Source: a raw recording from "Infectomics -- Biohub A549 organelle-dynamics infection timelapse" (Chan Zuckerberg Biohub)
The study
Live A549 human lung adenocarcinoma cells carrying a fluorescent organelle reporter and a viral-infection biosensor are filmed on Mantis, a label-free and light-sheet microscope, uninfected or infected with Zika or Dengue virus (MOI 5). The collection pairs organelle dynamics with label-free imaging across conditions; nobody chose this field for what it shows, and it may be uneventful.

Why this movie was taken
It is an uninfected control (well B4, no virus or vehicle). Top panel: fluorescence, green = G3BP1 (cytosolic; gathers in stress granules), magenta = mCherry viral sensor. From general knowledge, not the record, such sensors are anchored in the endoplasmic reticulum and move into the nucleus once cut by the viral protease. Bottom panel: label-free phase of the same field, one plane. 22 frames, 27.8 min apart, 5 to 14.73 h after the plate's other wells were infected; 0.190 µm per pixel. Fluorescence is a projection that may not span the cells' whole depth, shown at gamma 0.7 with fixed contrast; the brightest parts can saturate. Bleaching, drift and focus are uncorrected. Other fields of this well may overlap it.

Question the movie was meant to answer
Without virus, how do G3BP1 and sensor distribution, and cell shape, position and number, behave over about 10 h, as a baseline for infected wells?

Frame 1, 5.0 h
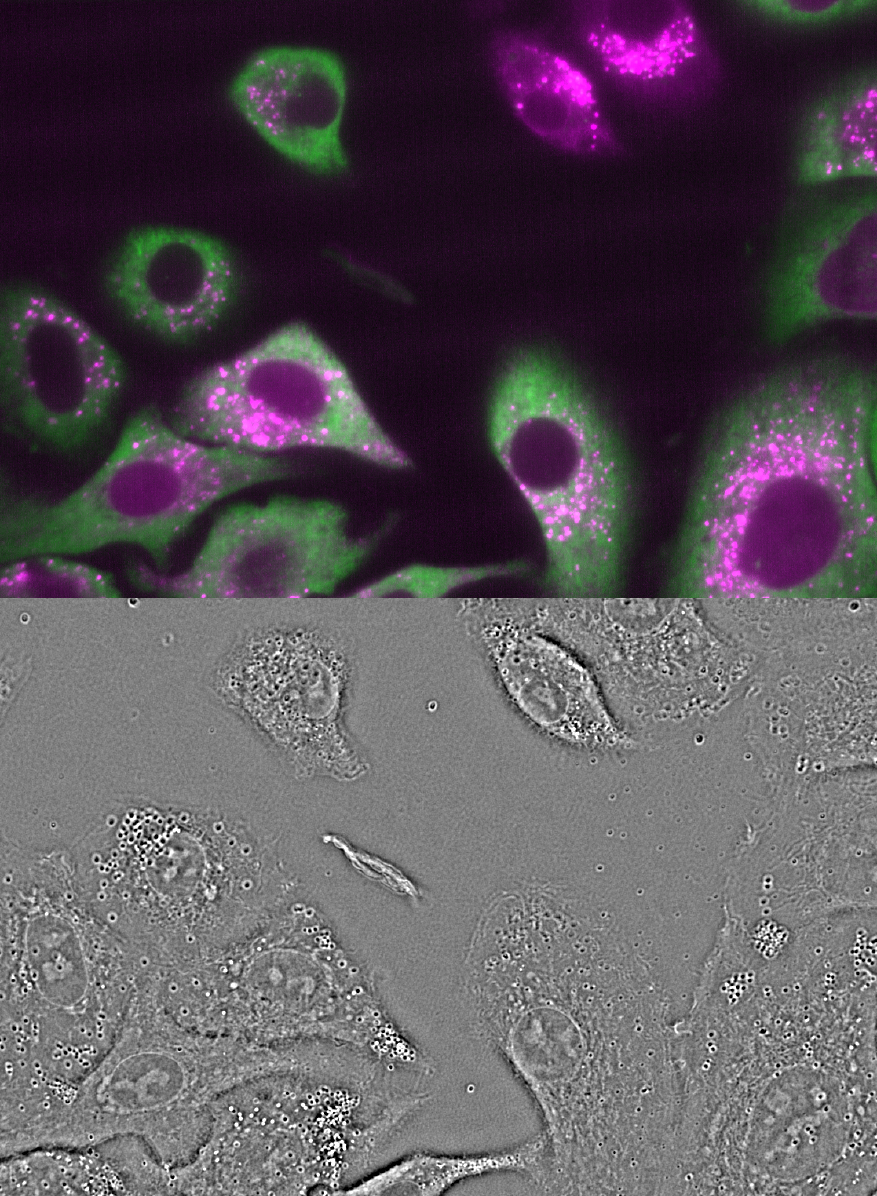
These are A549 lung carcinoma cells in a sparse, uninfected layer, spread flat beside bare substrate onto which they could crawl. G3BP1 is an RNA-binding protein that normally stays dispersed in the cytosol. When stress stalls translation initiation, it condenses with untranslated mRNA into stress granules, a response that flaviviruses suppress [PMC6613768]. The mCherry sensor presumably stays on the endoplasmic reticulum until a viral protease releases it to the nucleus, as in a published reporter of this type [PMC9640912], so this well tests how both reporters behave without that trigger.

The cells look unstressed: G3BP1 is smooth through the cytoplasm and excluded from nuclei, with no obvious granules. Two neighbours at the upper edge carry the sensor but almost no visible G3BP1 reporter, so expression varies between cells. In the slimmer of these the sensor also outlines the nucleus, as expected for a protein in the nuclear envelope and its connected reticulum. Elsewhere bright puncta crowded around the nuclei dominate; these are probably lysosomes or autophagic bodies, where mCherry stays fluorescent [PMC3931630], though aggregates are possible. Several nuclei already hold diffuse mCherry, most clearly in the large cell at lower right. With no virus present, nuclear signal alone cannot mean infection; leaky cleavage or free mCherry could explain it. Phase shows intact nuclei with nucleoli, thin lamellae, and clusters of refractile vesicles, probably lipid droplets or lamellar-body-like organelles.

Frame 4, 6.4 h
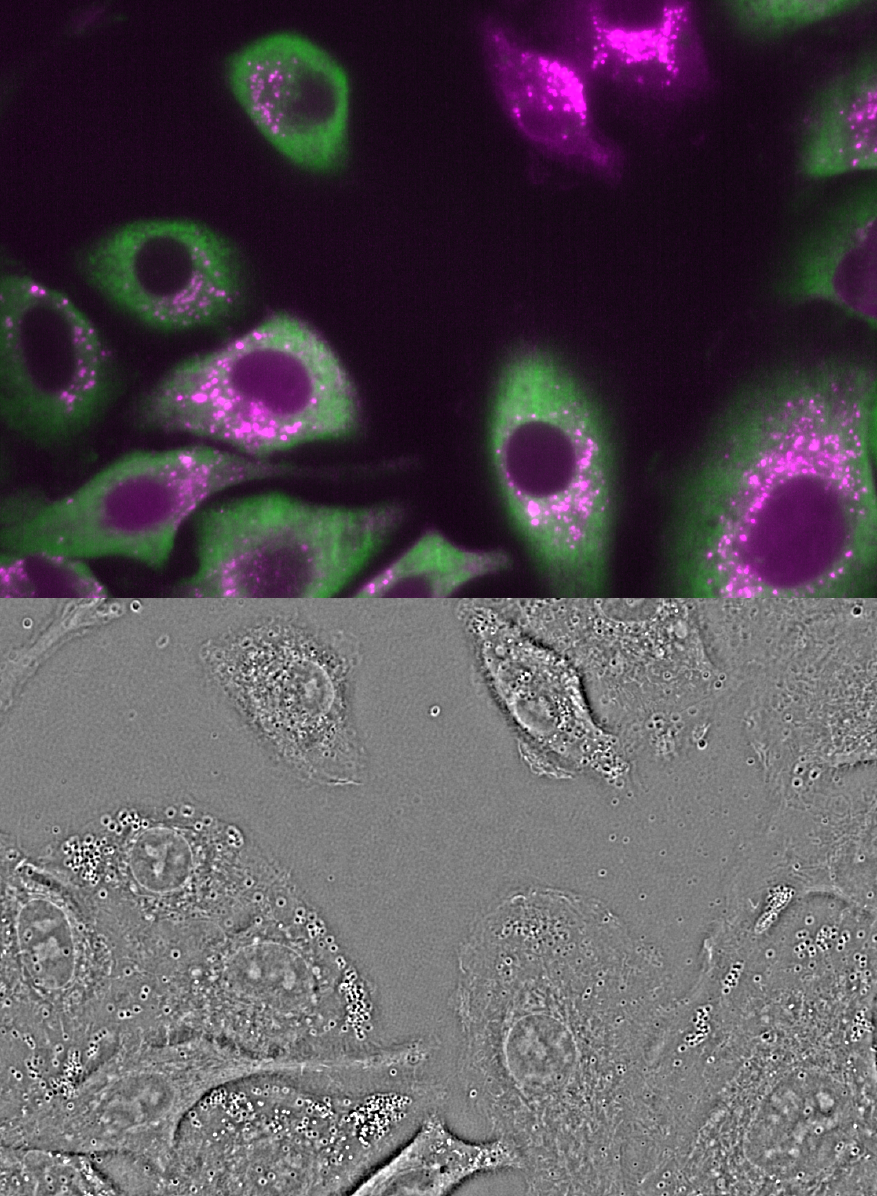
The cells are remodelling their edges, with front protrusion and rear retraction redistributing the cytoplasm while both reporters stay at baseline. The brightly labelled cell in the left-hand group withdraws its pointed tip within the first half hour and takes on a smooth, convex edge, probably as adhesions released and actomyosin pulled the tip in. Its neighbour below then extends a thin process along that border, reaching past it by 5.9 h and holding there. One sensor-only cell spreads a small lamella over bare substrate. The slender, apparently anucleate sliver in the gap, which carries a trace of reporter, is gone by 5.5 h; it was probably a detached cell fragment that crawled or floated off.

G3BP1 remains diffuse through these shape changes, so crawling alone does not trigger granules here. Sensor puncta stay beside the nuclei, whereas the refractile vesicles collect at other sites, often near cell edges, suggesting two distinct organelle populations. Nuclear mCherry shows no clear rise.

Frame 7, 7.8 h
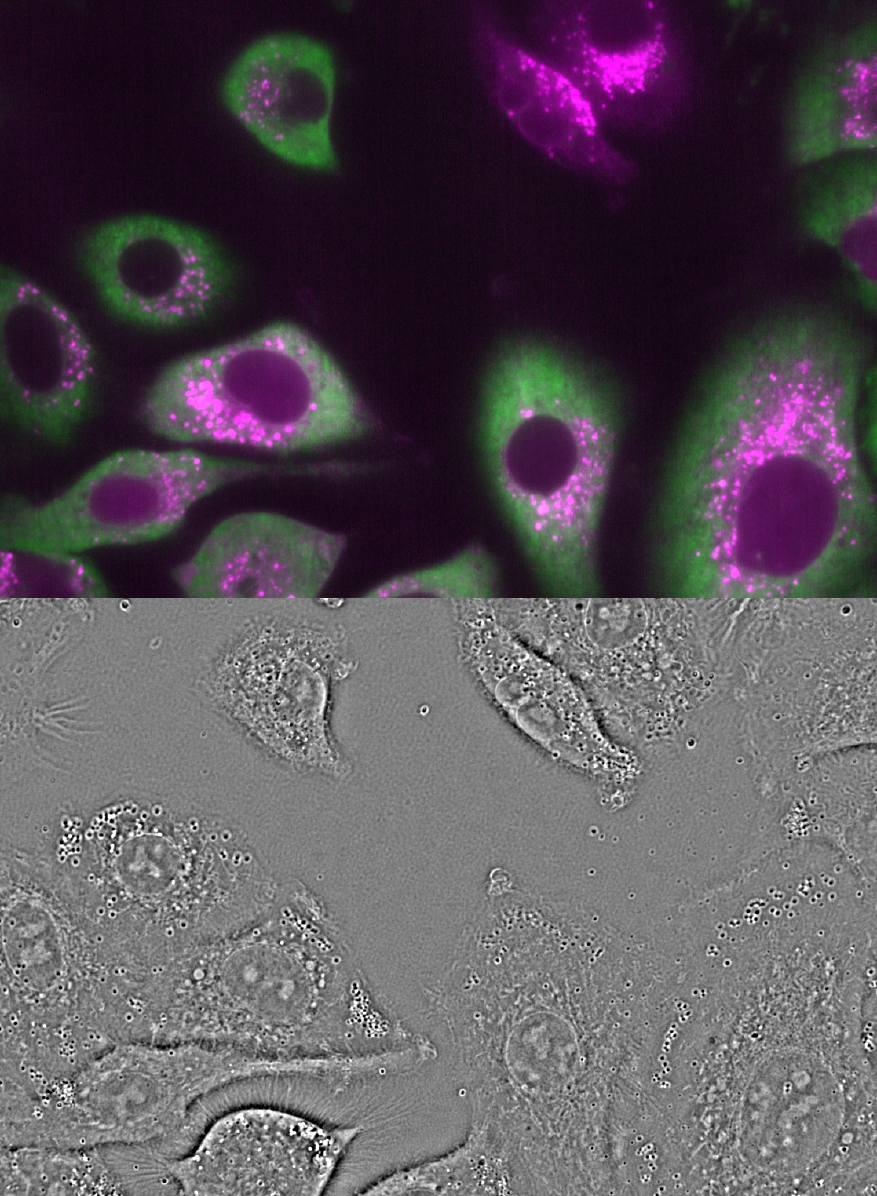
The cell beneath the elongated neighbour is entering mitosis. It stays stretched with a G3BP1-excluding nucleus through 7.3 h, then within one frame pulls into a thick dome and leaves fine, radiating retraction fibres anchored where its margin had been, as expected when adhesions are dismantled and cortical actomyosin tension rises. Its nuclear envelope has broken down in the same step: G3BP1 rises about sixfold in the former nuclear space, close to its cytoplasmic level, around a dark patch that is probably condensed chromosomes, and the nuclear mCherry loses its sharp border.

Elsewhere, the isolated cell pulls one flank into a concave edge beside its nucleus, while the large cell spreads on one side and its sensor puncta extend from the nucleus in that direction. Small anucleate pieces appear between cells at 7.3 h, some carrying faint reporter signal, suggesting shed cytoplasm. They have left those positions by 7.8 h, so such pieces can move within one interval.

G3BP1 remains free of obvious granules even in the rounding cell, and nuclear mCherry in the cells that are not dividing stays level. Here both reporters are redistributed by loss of the nuclear boundary, not by crawling.

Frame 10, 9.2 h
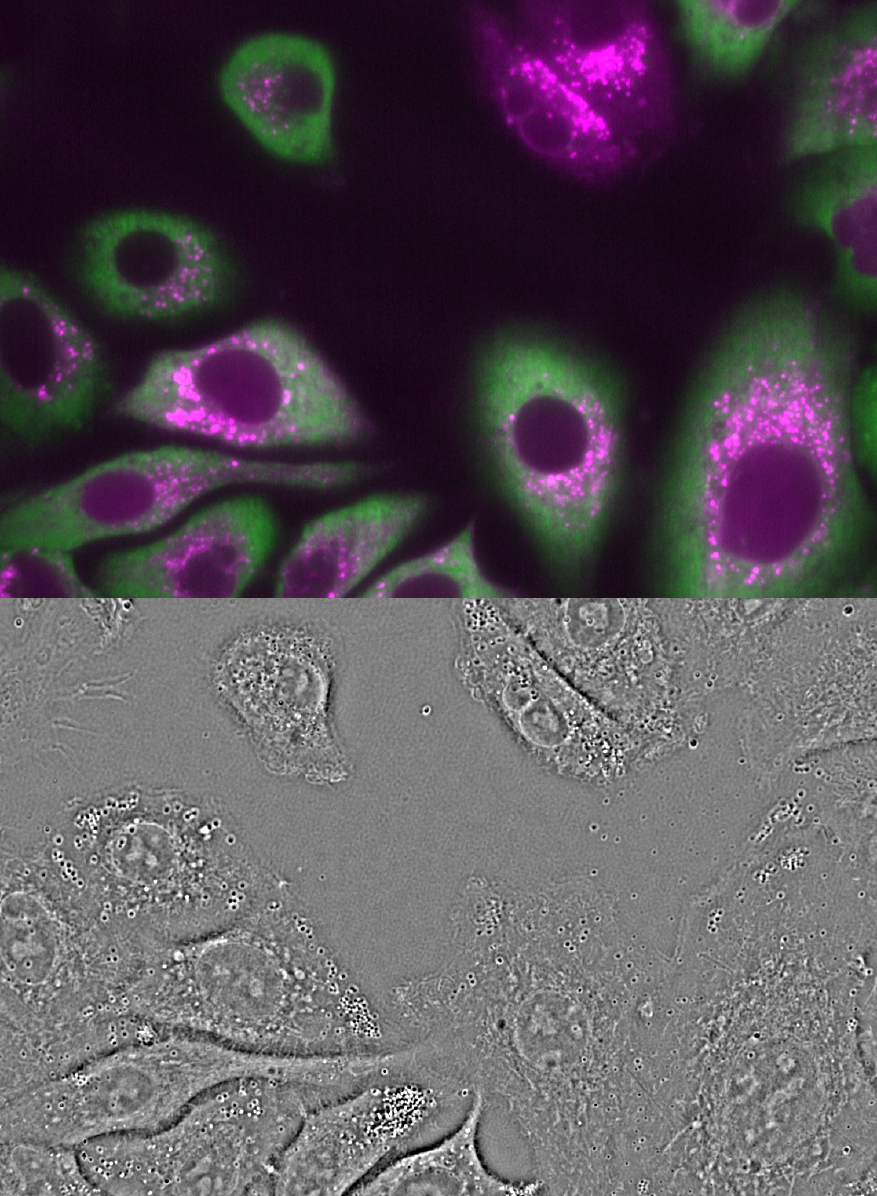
The cell that rounded into a dome at 7.8 h completes its division. By 8.2 h a deep cleft splits it into two lobes, presumably cut by an actomyosin ring. By 8.7 h two daughters have already flattened, and by 9.2 h both show re-formed nuclei. Sensor puncta lie in both lobes and then gather around the daughter nuclei, so these organelles are shared out at division. The mother's dense cluster of refractile vesicles goes mainly to one daughter and packs near its tip. G3BP1 stays diffuse throughout, without obvious granules.

Both daughter nuclei hold diffuse mCherry, but at about the level the mother's nucleus had before mitosis. Envelope breakdown probably lets this soluble pool mix with the cytoplasm, and it is then enclosed or re-imported as the envelopes re-form. Division therefore carries nuclear signal forward here; it has not visibly created it.

Elsewhere, the sensor-only cell retracts its pointed end into a broad edge, the elongated cell's process thickens, and a labelled cell moves in at the upper border.

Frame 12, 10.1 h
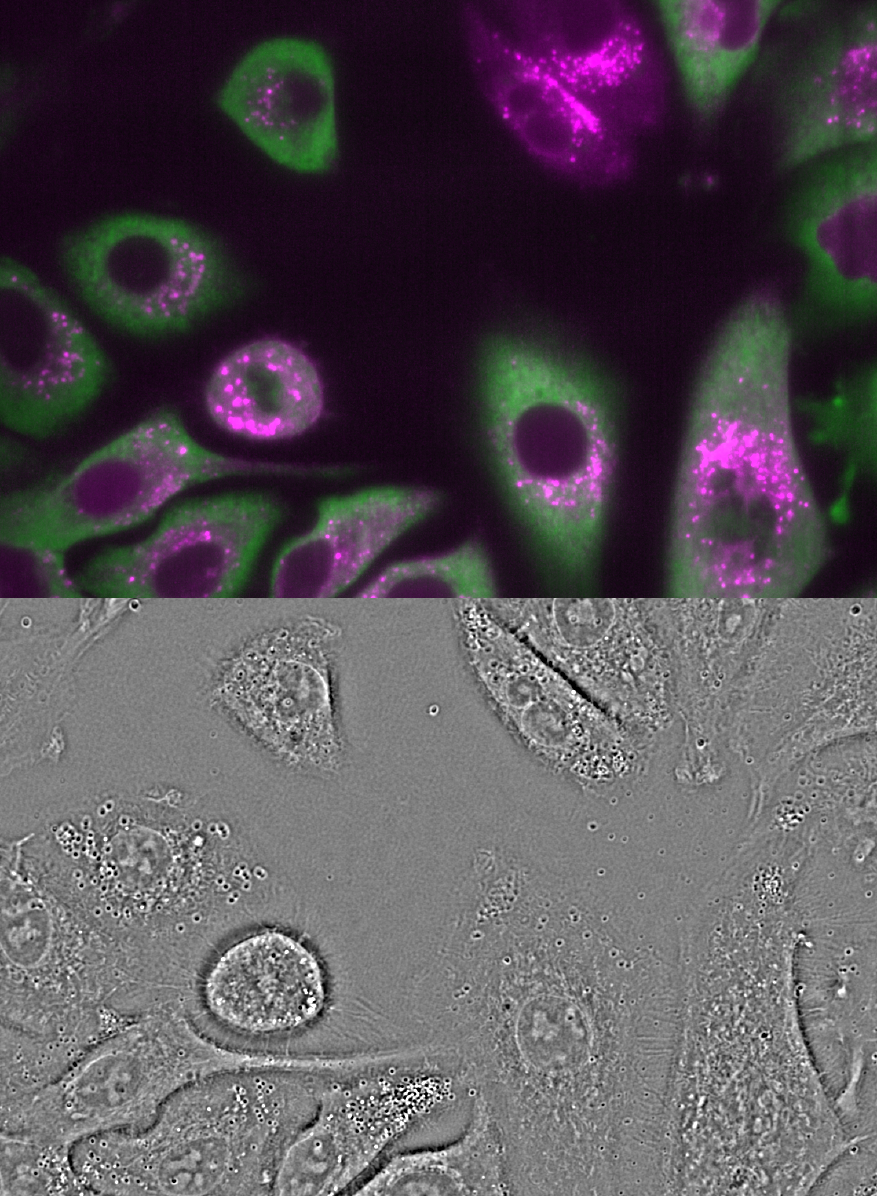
Two more cells appear to be entering mitosis. In the brightly labelled cell of the left-hand group, nucleoli and a clear nuclear outline are gone from phase by 9.6 h, while a ragged nuclear mCherry area persists and the cell is still spread. That suggests late prophase or early envelope breakdown. By 10.1 h the cell is a compact sphere trailing fine retraction fibres, as expected when adhesions are dismantled and cortical actomyosin tension rises.

The large cell keeps its nucleus through 9.6 h, then loses it within one frame. G3BP1 now enters the former nuclear space around dark patches, probably condensed chromosomes, and the nuclear mCherry disperses. This supports a soluble pool released at envelope breakdown. The cell narrows but is not yet round.

G3BP1 forms no obvious granules, and sensor puncta remain discrete around the chromosome region. Without blebbing or fragmentation, death seems less likely, though neither cell has divided yet.

Nearby, the upper labelled cell extends a narrow process over bare substrate.

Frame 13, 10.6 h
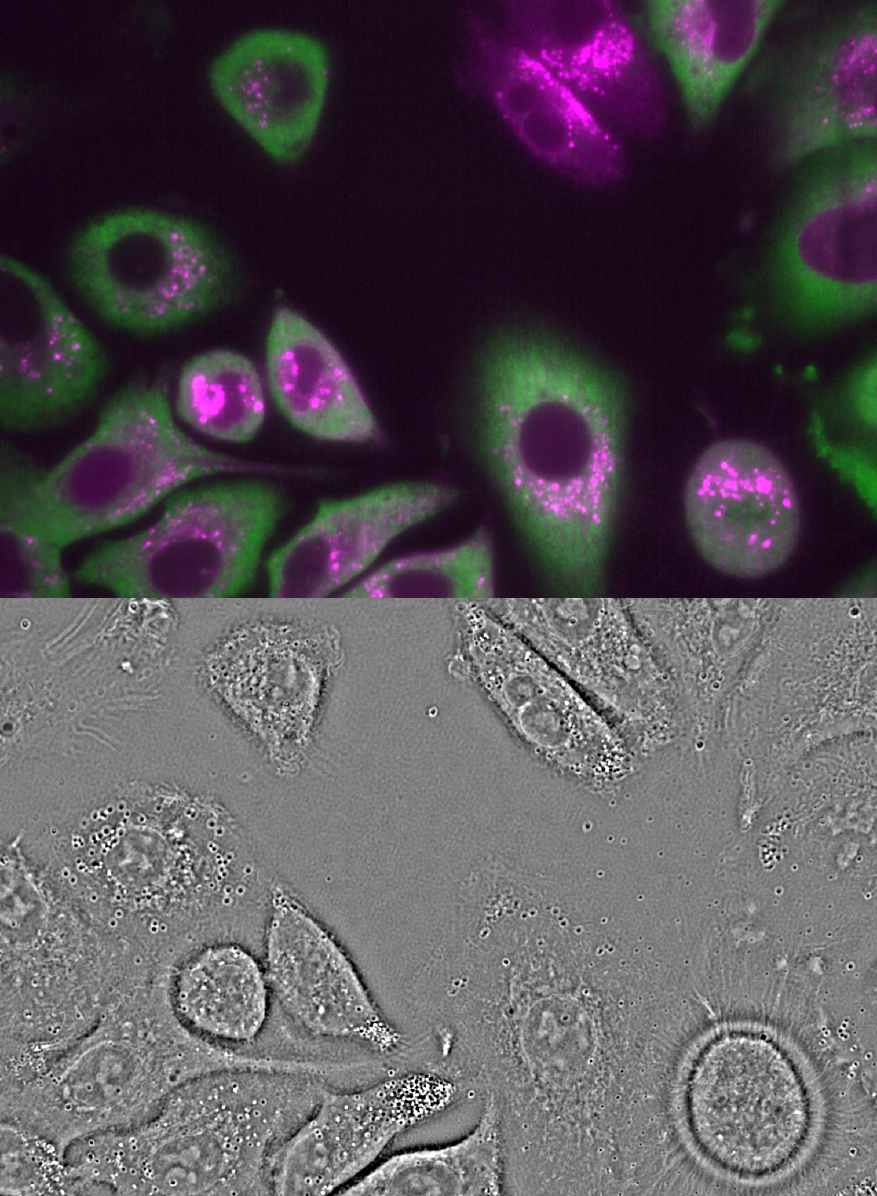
The left-hand cell has completed the division suspected at 10.1 h: within one frame interval, its sphere has become two separate daughters. Anaphase and furrowing must have fallen between frames. The daughters re-spread unequally, one already flattened and pointed at both ends while its sister remains compact, probably reflecting how quickly each rebuilds adhesions. Both inherit sensor puncta, clustered close to the chromosome or nuclear region. Diffuse mCherry may be re-entering the flatter daughter's nucleus, but the crowded puncta make this uncertain.

The large cell has now rounded fully, its broad attachment reduced to radiating retraction fibres, which supports mitotic entry. Its puncta lie around a central zone they largely avoid, probably because chromosomes and spindle exclude organelles; G3BP1 fills the rest without obvious granules.

Small G3BP1-containing pieces lie in the space it vacated, near a ragged bright neighbour. These are probably shed or thinly connected cytoplasm, not stress granules, as they lie outside the cell bodies.

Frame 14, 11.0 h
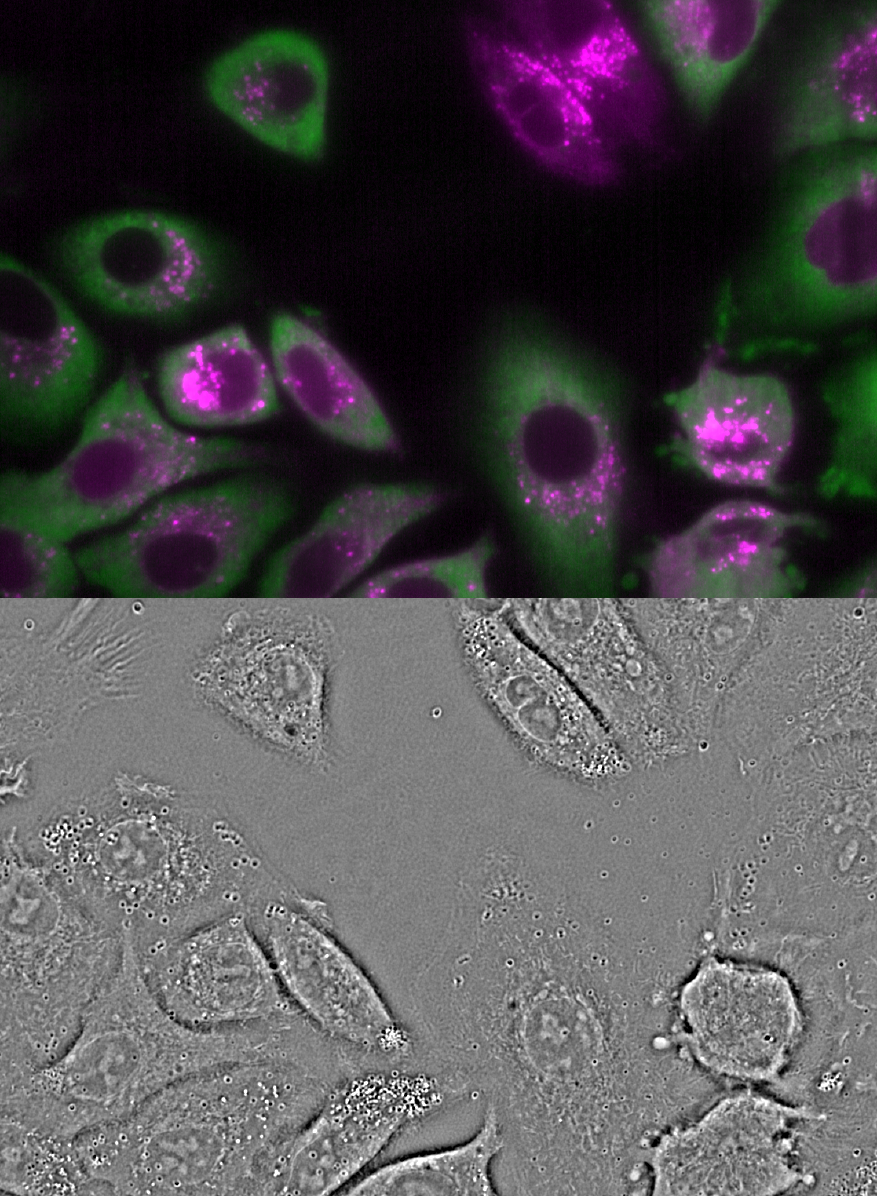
The large rounded cell has divided within one frame interval, confirming the mitosis inferred at 10.6 h. Its two daughters are separated by a clear cleft, though a thin bridge could still join them. Each contains a bar free of puncta lying parallel to the cleft, with sensor puncta on both sides. The bars are probably the segregated chromosome masses of telophase, with organelles partitioned around them.

Both daughters have ragged margins with small G3BP1-containing knobs that hold proportionally less sensor than the cell bodies. These are probably blebs and early re-spreading protrusions of mostly soluble cytoplasm. They lie at the cell edge, and G3BP1 stays diffuse inside, so they are not stress granules. Strands just outside the upper daughter have almost no sensor, matching the bright ragged neighbour, and are probably its material.

In the left-hand pair, the compact sister has caught up: it flattens into a polygon, and its nucleus reappears. Diffuse mCherry now clearly fills both sisters' nuclei, resolving the earlier uncertainty. In the sister that had been compact, it is close to the mother's level before mitosis, so a soluble pool that was already nuclear has probably been recaptured or re-imported as envelopes re-formed.

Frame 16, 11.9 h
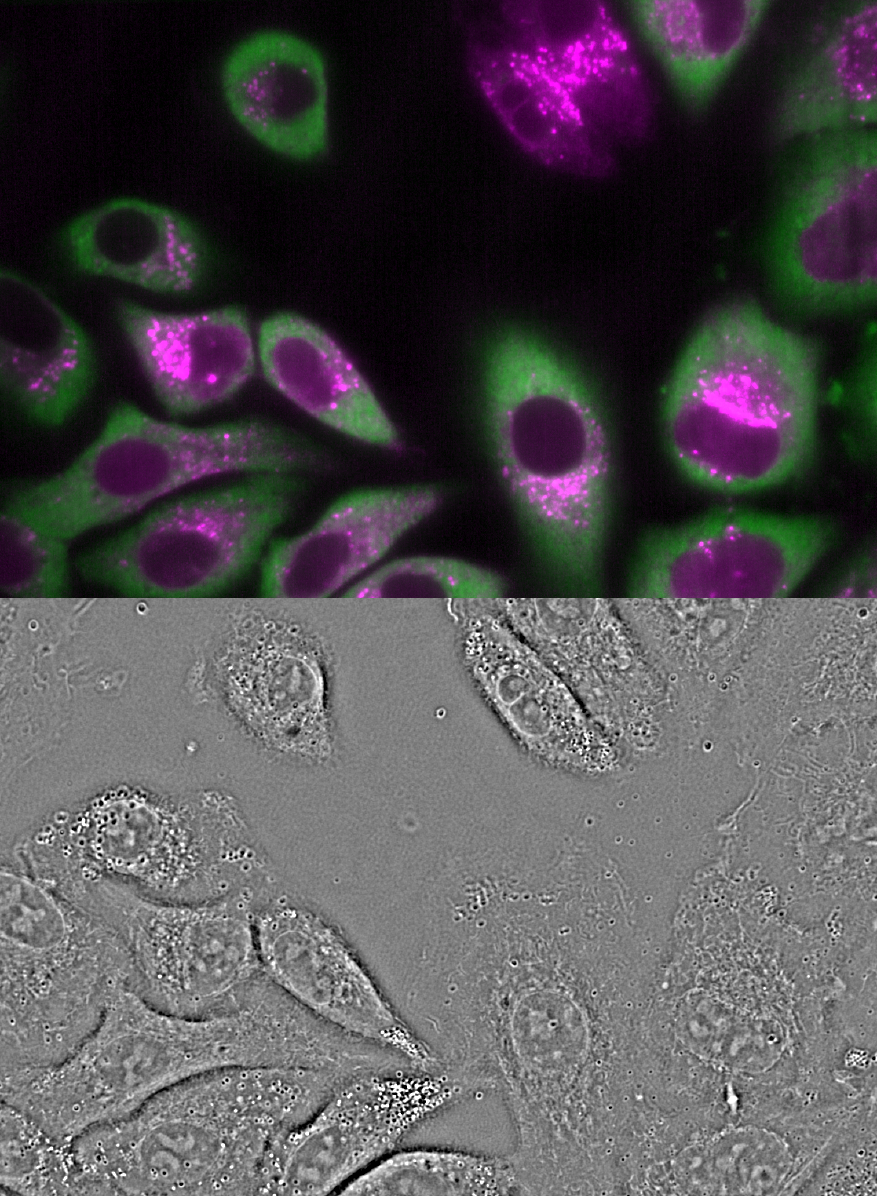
The large cell's daughters have left mitosis, rebuilding their nuclei and re-spreading within one frame interval. By 11.5 h each has a smooth nucleus where its punctum-free bar lay, supporting the telophase reading. Diffuse mCherry fills these nuclei while G3BP1 is excluded again, so the envelopes are probably sealed and importing. The nuclear level is only slightly above the parent's, so this looks like recovery of an existing pool rather than new cleavage.

The margins have smoothed, as expected when cortical tension relaxes and adhesions re-form. At 11.5 h a scatter of small G3BP1-containing beads lies around the daughters, and most are gone by 11.9 h, so some knobs were probably shed rather than drawn back in. In the upper daughter, sensor puncta gather mainly on the nuclear side away from its sister, probably drawn along microtubules toward the centrosome inherited from the spindle pole. A bright refractile body, probably a midbody, persists between the sisters, with faint sensor signal there, so abscission may be incomplete.

The left-hand sisters keep nuclear mCherry as the compact one extends a pointed corner. G3BP1 still forms no obvious granules.

